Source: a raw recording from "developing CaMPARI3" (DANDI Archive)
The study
CaMPARI is a fluorescent calcium sensor that violet light converts permanently from green to red while calcium is high. It also dims reversibly when it binds calcium, opposite in sign to GCaMP. The authors expressed CaMPARI1 and candidate variants in mice with viral vectors and compared them by two-photon imaging of visual cortex.

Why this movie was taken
It is one of many recordings comparing variants. It shows CaMPARI1 variant 14 (PHP.N-capsid virus, retro-orbital injection) in living mouse phpV14-3, about 120 µm deep, excited at 950 nm, during visual stimulation whose type and timing are not stored. Left: fluorescence. Right: same area, fall below each pixel's 85th percentile in this clip, in noise units (1 black, 17 white), so dimming appears white. The clip covers 0 to 59.6 s in 150 frames, 0.4 s apart, each averaging 12 raw frames, with smoothing. It is a 172x172 px crop of a 512x512 field, placed using the authors' traces, so not a random sample. Motion and bleaching were not corrected; faint flickering mottle is noise, and tissue movement, bleaching, stray light or vessel shadows can also appear. Scale not recorded; the view may be rotated or mirrored.

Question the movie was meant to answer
Does the sensor's fluorescence change during the recording, and if so where, when and how reversibly?

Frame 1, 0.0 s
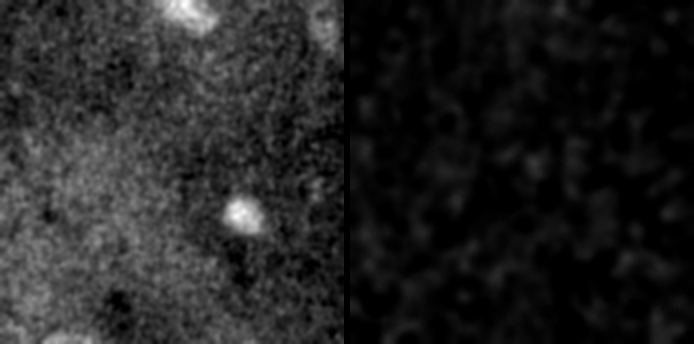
Neurons in the superficial visual cortex of a living mouse, probably near the layer 1 to layer 2 border at this depth, are carrying CaMPARI1 variant 14, delivered through the blood by a virus. A few cells hold enough sensor to stand out: one compact cell body lies right of centre, with others cut off at the top and bottom edges and a fainter one in the upper right corner. The hazier signal between them is probably neuropil, the mesh of dendrites and axons, and the small dark patches may be vessels or cells without sensor.

When a neuron spikes, voltage-gated channels let calcium in. In CaMPARI, calmodulin binds that calcium and wraps a partner peptide, which changes the chromophore's surroundings so the green form dims. As pumps and exchangers clear the calcium, the sensor should release it and brighten again. This reversible dimming is the readout here; permanent conversion to red would need violet light as well. Visual input should therefore appear as cells or processes losing fluorescence and then recovering.

For now the tissue sits slightly below its bright, low-calcium reference. The dimming map carries a faint mottle over the whole field, and the neuropil and the bright cells are all roughly 10 to 25% short of their upper level. A small shared calcium load could do this, but no cell stands out from its surroundings, and one frame cannot separate a load from noise at the start of the clip.

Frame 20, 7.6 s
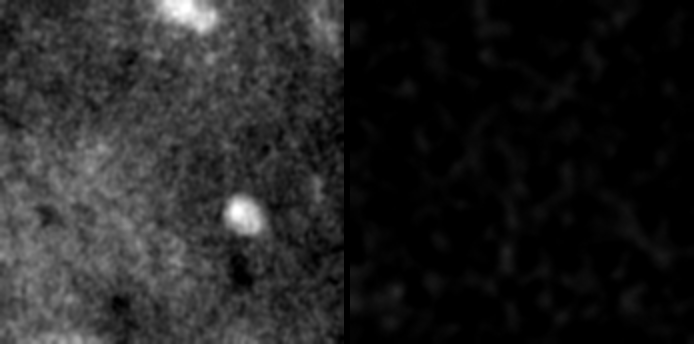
The neurons and surrounding neuropil brighten over the first two seconds and then settle at their bright, low-calcium level. The dimming map turns almost black by 2 s and stays nearly so to about 7 s, with a faint flicker near 3 s. The upper cell, cut off by the edge of the view, keeps brightening longest: its lower lobe is about a third brighter at 6.4 s than at the start. If calcium sets the level, a small load present at the start has been cleared, and the sensor is now close to the top of its range for this clip.

By 7.6 s that lobe has slipped back from its peak and a faint, scattered mottle returns, but it outlines no cell and is weaker than at the start, so it does not count as a response. Either the visual stimulus has not yet driven these cells, or they fire too sparsely for this variant to report; the unstored stimulus timing leaves both open. Brightness that rises rather than falls also argues against fast bleaching so far.

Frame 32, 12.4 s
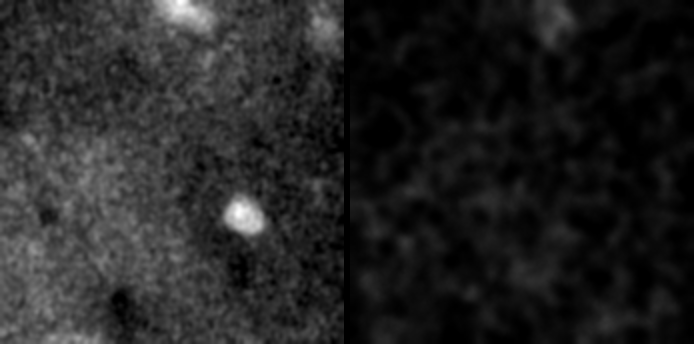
The upper cell gives the first dimming that follows a structure. Its lower lobe starts to fade at 12.0 s and has lost nearly 30% of its signal by 12.4 s, with the rest of its visible body about half as strongly dimmed. Calcium has probably risen in that cell after a few spikes and is binding the sensor's calmodulin. The loss spans the whole visible cell, so a small shift across one steep edge would not explain it well; the compact cell moves by only about 3% of its width and shows little dimming.

The neuropil also dims broadly at 12.4 s, by about a fifth. It dimmed by about 15% at 8.0 to 8.4 s, with the upper cell following weakly, and both returned to their bright level by 10.0 to 10.8 s, so bleaching does not explain these fluctuations. Shared synaptic input to many fine processes is the simplest reading; in other visual cortex work, neuropil calcium signals reflect large groups of dendrites and axons (PMC5519560). A blood-volume change could still contribute.

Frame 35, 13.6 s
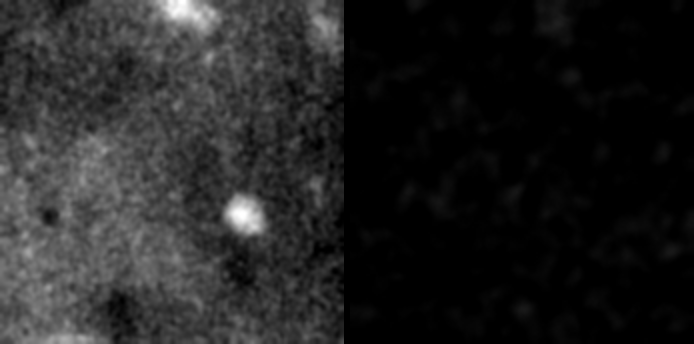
The neuropil recovers almost to its bright, low-calcium level, while the upper cell follows more slowly, so whatever dimmed them at 12.4 s was reversible. Neuropil dimming falls from about a fifth to about 5% by 13.6 s. The upper cell's lower lobe has regained only about 40% of its loss by then, although the rest of its body is nearly back. If calcium caused this, pumps and exchangers are clearing it sooner from fine processes than from the cell body, or the cell kept spiking a little longer.

The return rules out bleaching or permanent conversion, and persistence over several frames makes noise unlikely at that cell, though temporal smoothing stretches any short event. The different speeds also argue against one field-wide brightness change. Slow calcium release by the sensor may lengthen the tail: purified CaMPARI1 unbinds calcium at about 0.3 per second (PMC6202339), though this variant's rate is not given. The compact cell brightens slightly and shows no calcium entry. This is a plausible small transient, but not a proven visual response.

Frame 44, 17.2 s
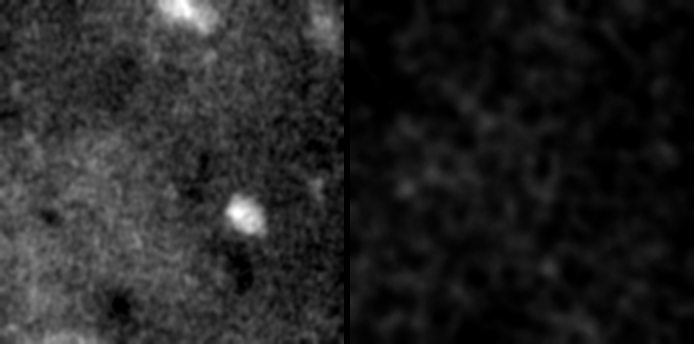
The neuropil first returns to its bright, low-calcium level and then dims broadly, and the upper cell dims with it. The dimming map is almost black from 14.4 to 16.0 s, including at the upper cell by about 15 s, so the change at 12.4 s had fully reversed. By 16.8 s dimming spreads across most of the neuropil, and it persists at 17.2 s at about a fifth of the signal.

If this is calcium, many dendrites and axons are binding it together, as shared visual input or a change in arousal could produce. The upper cell's lower lobe loses about the same fraction as the neuropil around it, so it makes no separate patch and gives no evidence of extra spiking there. The compact cell stays within about 5% of its bright level. Its position and shape are unchanged within noise, which gives no support to tissue movement, but a blood-volume change could still dim the neuropil without calcium. The sudden onset after stable brightness makes bleaching unlikely. Whether it reverses is not yet known.

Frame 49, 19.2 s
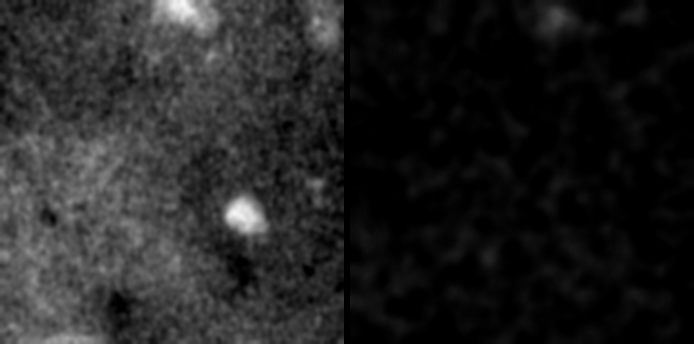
The upper cell dims further just as the neuropil recovers, so the two now part ways. The neuropil's broad dimming weakens from 17.6 s and is about halved by 19.2 s, roughly two seconds after its peak. Whatever caused it is therefore reversing, which rules out bleaching.

In the upper cell, the lower lobe stays about 20% down through 18.0 s, then deepens to about 30% at 18.8 s and begins to ease at 19.2 s. As the neuropil clears around it, the cell becomes a distinct patch. This is the same lobe that dimmed at 12.4 s, now moving opposite to the neuropil, so a field-wide brightness change cannot explain it. Calcium is probably building up there over several spikes and loading the sensor's calmodulin. The compact cell shows no matching dimming, so any activity is not shared equally by all labelled cells. The signal is still small, and only part of this cell is in view.

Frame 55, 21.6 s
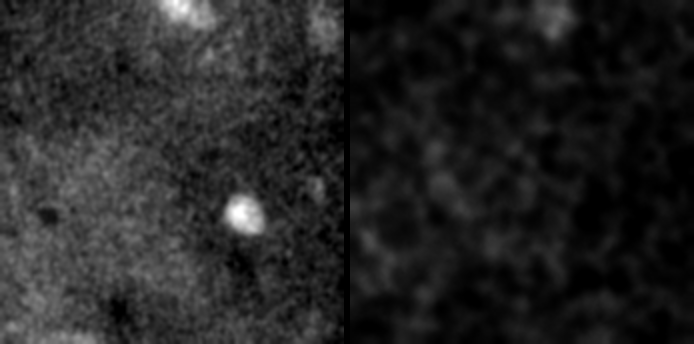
The upper cell recovers only partly, then dims again together with the neuropil. Its lower lobe returns to about 15% below its bright level at 20.0 to 20.4 s, while the neuropil is within about 10% of its own, so the cell may still hold some calcium when the next rise begins. Dimming restarts in both at 20.8 s. By 21.6 s the neuropil is down by about a quarter, mainly left of the compact cell, and the upper lobe by about a third, its deepest so far.

Broad neuropil dimming has now appeared near 8, 12.4, 17.2 and 21.6 s, roughly every four to five seconds. Repeated visual input could load calcium into many fine processes at such intervals, but the stimulus times are unknown. Spontaneous network rhythms are another possibility, especially if the mouse was anaesthetised, which is not recorded. A blood-volume rhythm could also contribute. The compact cell shows no dimming, so it did not share this rise, and its outline and position stay within their usual noise.

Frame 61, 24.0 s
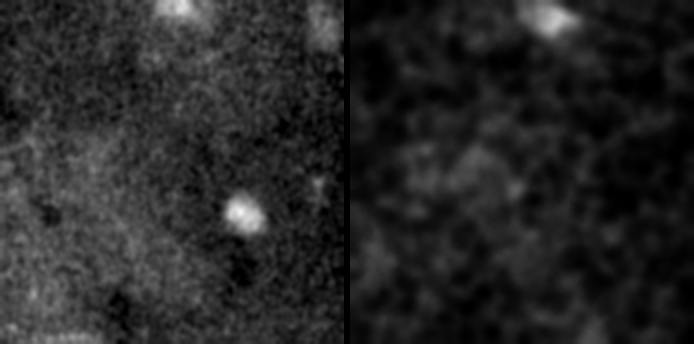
The upper cell now dims more strongly than at any earlier point, making a calcium rise there more convincing. Its lower lobe stays about a third below its bright level through 22.8 s while the neuropil recovers only slightly, then falls through 23.2 and 23.6 s to more than half gone at 24.0 s. The rest of its visible body loses over a quarter, so the dimming is not confined to an edge. This climb over about a second suits repeated spikes adding calcium faster than pumps clear it, so more of the sensor's calmodulin is loaded.

The neuropil deepens again from 23.2 s to about a third down, strongest above and to the left of the compact cell, so shared input is likely. Because it had not cleared from 21.6 s, this is a second rise on the same episode rather than another beat of the four-to-five-second rhythm.

The cell at the upper right and the one at the lower edge dim more weakly. The compact cell fades by about 13%, hardly more than its earlier drifts, so calcium entry there is only suggested. It holds its position and shape, and the thin process near the right edge stays as distinct as at rest, so tissue movement is a poor explanation.

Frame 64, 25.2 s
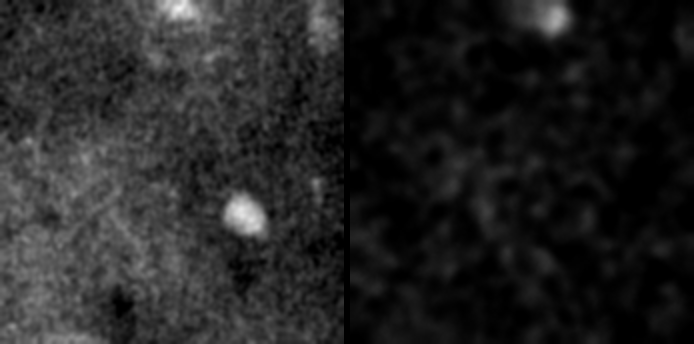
The neuropil and the upper cell both turn toward recovery, the neuropil faster. The upper cell reaches its deepest dimming of this episode at 24.4 s, with its lower lobe down by about 55%. By 25.2 s it has regained about a fifth of that loss, whereas the neuropil has regained nearly 40%, though a faint dimming still covers it. The upper cell's patch thins at its left side, yet its lower right part remains clearly dimmed.

If this is calcium, the slower cell body recovery would make sense: a soma has less membrane per volume than thin processes, so pumps take longer to clear its load, and further spikes could also prolong it. A change in overall brightness would not give the two different speeds.

The compact cell stays about 12% below its bright level, a weak and uncertain dimming. Fine oblique processes look clearer in the neuropil, but the compact cell does not shift measurably, so there is little sign that the imaged plane has moved.

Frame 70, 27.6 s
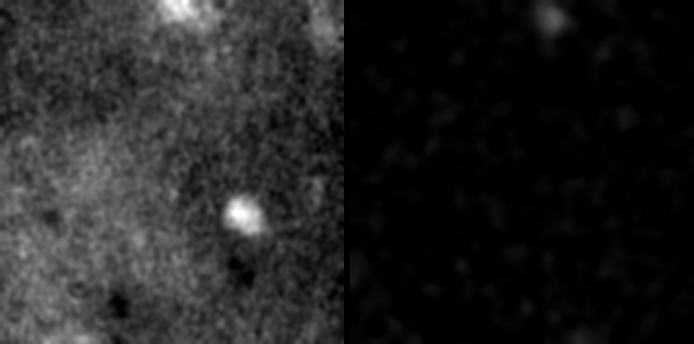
The neuropil returns close to its bright, low-calcium level while the upper cell is only about halfway back. Both hold a plateau from 25.6 to 26.8 s, the upper lobe near 40% down and the neuropil near 20%. Both then brighten through 27.6 s, when the neuropil is within about 6% of its bright level but the lobe is still about 30% down. The neuropil has been dimmed for over six seconds, since 20.8 s.

If this is calcium, a plateau followed by decay suggests that continued input and spiking kept the sensor's calmodulin loaded until firing slackened and clearance won. The longer tail in the cell body could be slower clearance there or a few more spikes; slow release from this variant could add to it, but the same sensor recovers sooner in the neuropil, so release alone does not explain the lag.

The compact cell brightens to its resting level. A small dark spot at the far left darkens and lightens again, but its flicker is not clearly above noise, so it is weak evidence for a shifting plane.

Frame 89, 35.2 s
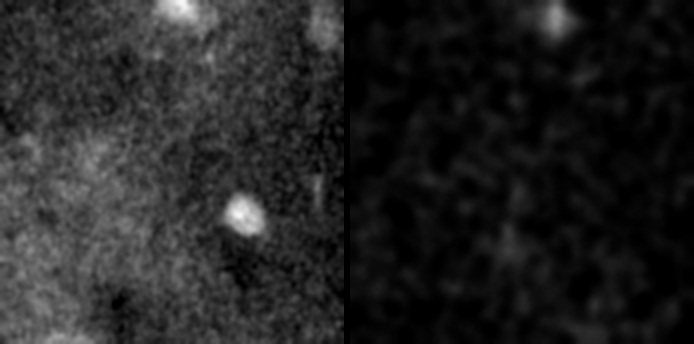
The upper cell almost completes its recovery, rests for barely a second, and then dims twice more together with the neuropil. At 28.8 s the dimming map is almost black and the lower lobe is only about 10% down. If the long episode was calcium, the load had been cleared and the sensor had released it.

The first new dip starts at about 29.6 s and peaks at 32.0 s, when the lobe is down by about 30% and the neuropil by about 14%. It mostly reverses by 33.6 s. The second starts at 34.4 s, and by 35.2 s the lobe has lost about 40% and the neuropil about 18%. Bursts of spikes with shared synaptic input would do this, and two rises some three seconds apart fit no fixed rhythm.

The compact cell dims by only about 10% at 35.2 s, within its earlier drifts. Its position and shape stay within their usual noise, and small bright processes keep their contrast, so depth movement is not a convincing cause. Each dip is strongest in the upper cell, as cell-specific spiking would give.

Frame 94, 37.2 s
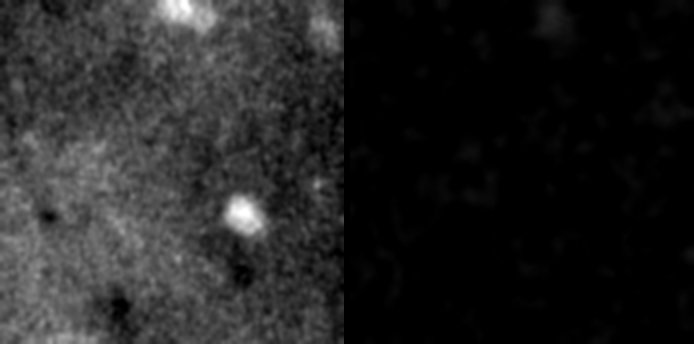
The neuropil returns to its bright, low-calcium level while the upper cell recovers later. The upper cell's dimming peaks at 35.6 s, just after the neuropil's. Neuropil dimming is about halved by 36.4 s and almost gone at 37.2 s, whereas the upper cell's lower lobe is still about 30% down at 36.4 s and 20% at 37.2 s, half its peak loss. This episode is therefore reversing too, again ruling out bleaching or permanent conversion.

The later recovery could reflect slower calcium clearance from a cell body than from fine processes, or spiking that outlasts the shared input. The same order followed the episodes at 12.4 and 24 s, which makes it less likely to be chance.

The compact cell is back at its bright level and in the same place. A dark spot at the far left and the thin process near the right edge change slightly in appearance, but no shift of the tissue accompanies the recovery. A small depth change cannot be excluded, yet nothing shows that it drives the dimming.

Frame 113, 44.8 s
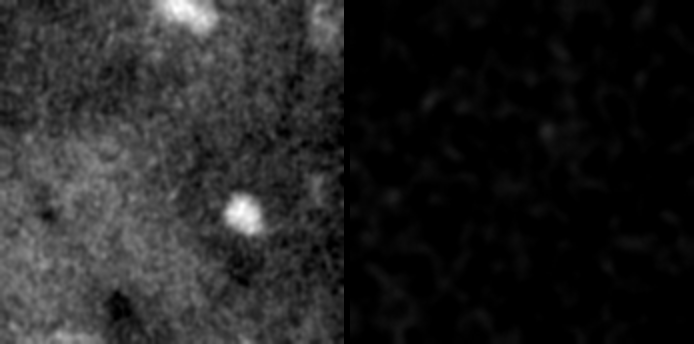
The upper cell and the neuropil rest near their bright, low-calcium level for most of this interval. The upper cell's lower lobe is within about 10% of it by 38.0 to 38.4 s, so the episode that began near 34.4 s has essentially reversed. A smaller dip follows: at 39.6 s the lobe is down by about 22%, with the neuropil about 9% down, and it has mostly faded by 40.8 s. If this is calcium, a few spikes would be enough. At 42.4 s the dimming map is almost black and every cell is at or above its reference, so the sensor has lost little brightness to bleaching after more than 40 s.

The faint mottle at 43.6 to 44.8 s outlines no cell, and the compact cell stays bright. Without stimulus times, it is open whether this quiet stretch marks a pause in visual input or simply sparse firing.

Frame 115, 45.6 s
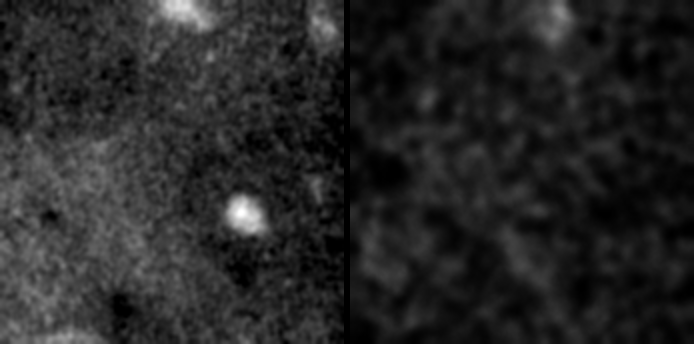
The neuropil and the upper cell leave their bright, low-calcium level together, so a new dimming episode is starting. At 45.2 s each has lost nearly a fifth of its signal, the upper cell mainly in its lower lobe. By 45.6 s the neuropil is down by about 30% and the lobe by nearly 40%, so the cell begins to stand out from its surroundings. This onset, within less than a second over the whole field, is faster than any earlier one.

Shared synaptic input reaching many dendrites and axons, with spikes in the upper cell, would give this pattern. Nothing separates the two in time at 0.4 s sampling with smoothing, so the order of input and spiking cannot be read here.

The cell at the upper right also dims slightly, and the compact cell by about 7%, within its usual drift. The thin process near the right edge stays in place and distinct while its surroundings fade, so the imaged plane has probably not moved far.

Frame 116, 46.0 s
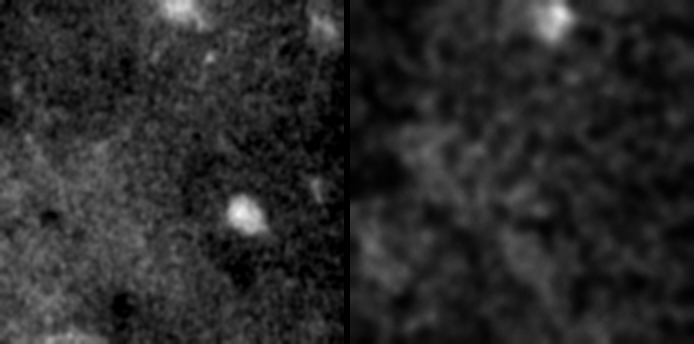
The upper cell drives this episode further: its lower lobe has lost more than half its signal at 46.0 s, from under 40% at 45.6 s, and the rest of its visible body is down by over a quarter. If this is calcium, a burst of spikes is adding it faster than pumps clear it, so more of the sensor's calmodulin is loaded.

The neuropil deepens at the same time to more than a third down. Its dimming is strongest above, left and below-left of the compact cell, with a gap at the far left where a small bright structure stays near its bright level. A uniform fall in brightness would not spare such structures, but local differences in synaptic activity could.

The compact cell now begins to dim as well, by about 13%, roughly half a second after the others, and the upper right cell by about a fifth. A small spot beneath the upper cell and the thin process near the right edge stand out more clearly because the tissue around them fades while they hardly do. That is the opposite of what a depth shift should do, since small structures lose more signal than cell bodies when the plane moves (PMC7318612).

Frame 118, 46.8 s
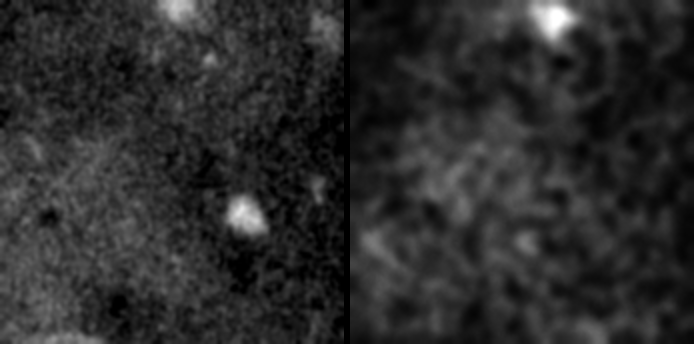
The upper cell dims further over these 0.8 s, so this episode has not begun to recover. Its lower lobe is now about 65% down and levelling off, while the rest of its visible body keeps falling to about 35% down. If this is calcium, continued spiking is keeping entry ahead of the pumps, and the lobe's flattening may mean that its sensor is approaching saturation. The loss is not one-sided, so the cell's edge leaving the imaged plane is not enough to explain it.

The neuropil deepens to just over 40% down, and its patches merge into a broad region left of the compact cell, as widespread synaptic input would give. The upper right cell has lost nearly 30%.

The compact cell continues to fade slowly, now by about 18%, more than at any earlier time, so modest calcium entry there is likely. Its position shifts by no more than a few percent of its width. The process near the right edge remains clear, so movement does not readily account for so broad a loss.

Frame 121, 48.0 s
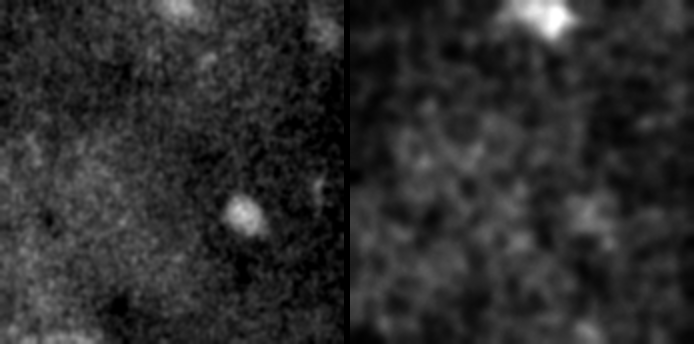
The compact cell joins the episode clearly, with a patch in the dimming map that follows the cell itself. It has been fading since about 46.0 s, and its loss grows from about 24% at 47.2 s to nearly 30% at 48.0 s. If this is calcium, modest spiking is loading its sensor's calmodulin, starting within about half a second of the upper cell but rising more slowly.

The upper cell reaches its peak at 48.0 s. Its lower lobe has stayed about 65% down since 46.8 s, while the rest of its body has deepened to about 45%, so calcium is probably raised through the whole visible soma. The upper right cell is down by over a third.

The neuropil holds a plateau of about 40% and has just begun to ease. Four cells and the neuropil, counting the one at the lower edge, now dim together, which points to strong shared input or a change in network state. The compact cell keeps its size, shape and position, and most small bright processes keep their contrast, which argues against a depth shift. One small bright spot left of the compact cell does fade with the tissue and may belong to an active process.

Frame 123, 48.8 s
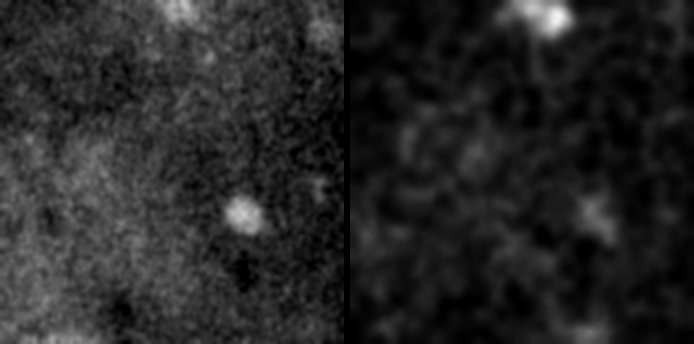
The neuropil recovers first again, while the upper cell and the compact cell stay dimmed. Neuropil dimming eases from about 40% at 48.0 s to under 30% at 48.8 s. Over the same time the compact cell hardly changes, still about 28% down, and the upper cell gives back only a small part of its loss, with its lower lobe near 58% down. A general loss of brightness cannot explain these different speeds.

If this is calcium, fine processes are clearing their load quickly, while larger cell bodies, or continued spiking, keep the sensor's calmodulin loaded. The sensor is the same everywhere, so its release rate alone would not separate cell bodies from neuropil, although a higher load takes longer to clear.

The compact cell's dimming has now lasted more than two seconds, so noise is ruled out. Its patch runs obliquely along the cell's long axis and covers its body, and the cell keeps its outline within noise. This supports a real calcium rise in that cell, although spiking itself is not recorded.

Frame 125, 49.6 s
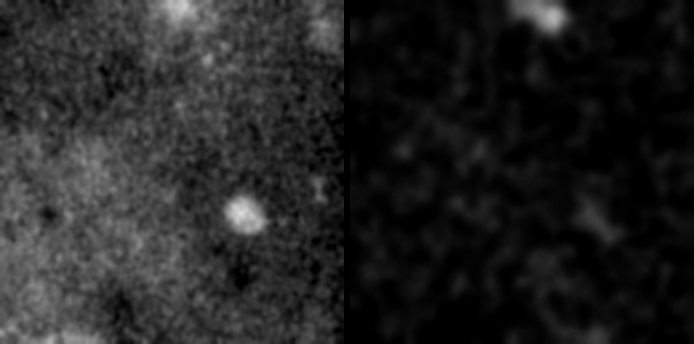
The two cells now follow the neuropil into recovery. By 49.6 s the neuropil's dimming has fallen to less than half its peak and looks faint in the map. The upper cell remains the strongest signal, about four seconds after its onset, with its lower lobe down by about 45%. The compact cell has regained about a third of its loss and is still about 20% down, so its dimming is reversing and bleaching cannot explain it.

If this is calcium, firing has probably slackened and pumps are unloading the sensor's calmodulin. The compact cell and the upper lobe have each given back roughly a third of their loss, so the smaller load is not clearing noticeably faster than the larger one. Both lag behind the neuropil.

The compact cell brightens without a measurable change of size or position, as calcium release would give. A slight return of the imaged plane cannot be excluded but is not needed to explain this.

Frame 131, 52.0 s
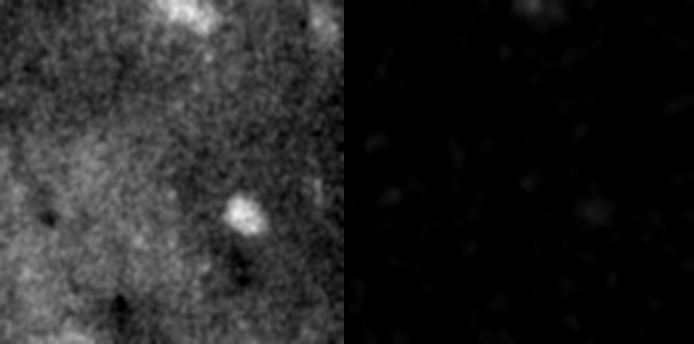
The upper cell completes most of its recovery, and the neuropil is back at its bright, low-calcium level. The upper lobe brightens from about 40% down at 50.0 s to about 12% at 52.0 s, ending its deepest episode, nearly seven seconds long. If this is calcium, spiking has probably slackened and pumps are clearing a larger load than in earlier episodes, letting calmodulin in the sensor release it. The nearly black neuropil shows little lasting loss to bleaching.

The lobe recovers before the rest of the cell, which is still about 16% down, so the remaining trace lies farther left. The two parts may clear at different rates, or the lobe may belong to a neighbouring cell.

The compact cell stops recovering at about 50.4 s and stays roughly 10 to 14% down through 52.0 s, giving a weak patch over its body. Residual calcium or a few more spikes could hold it there. The neuropil reaches half recovery at about 49.6 s, the lobe and the compact cell at 50.4 s, and the rest of the upper cell at 51.2 s, so every cell body measured here trails it except the upper right one, which keeps pace.

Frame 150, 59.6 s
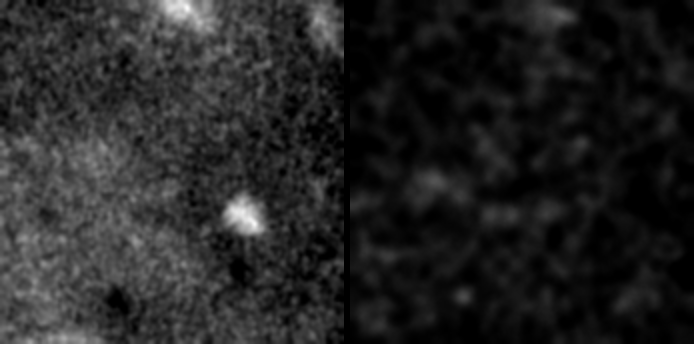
The upper cell finishes its recovery, and both it and the neuropil rest at their bright, low-calcium level from about 53 to 55.6 s. The long episode was therefore fully reversible, with little bleaching after almost a minute. The compact cell is last, reaching its bright level at about 55 s. If calcium drove this, pumps have cleared the load and the sensor's calmodulin has released it.

A new small episode starts at 56.0 s and peaks at 56.8 s, with the upper lobe about 26% down and the neuropil about 14%. It recovers only partly by 58.0 s before both dim again. By 59.6 s the neuropil is down by about a fifth, most clearly left of the compact cell, and the upper lobe by about 30%. The compact cell dims by only about 10%, within its usual drift. Shared synaptic input could cause this, but the tissue looks grainier at the clip's end, so noise probably contributes, and recovery cannot be checked.

Overall, the upper cell dims repeatedly and reversibly over seconds, usually with the neuropil, and once with every labelled cell. Calcium is the likeliest cause, since the tissue shows no matching movement, but unknown stimulus times leave visual responses unproven.

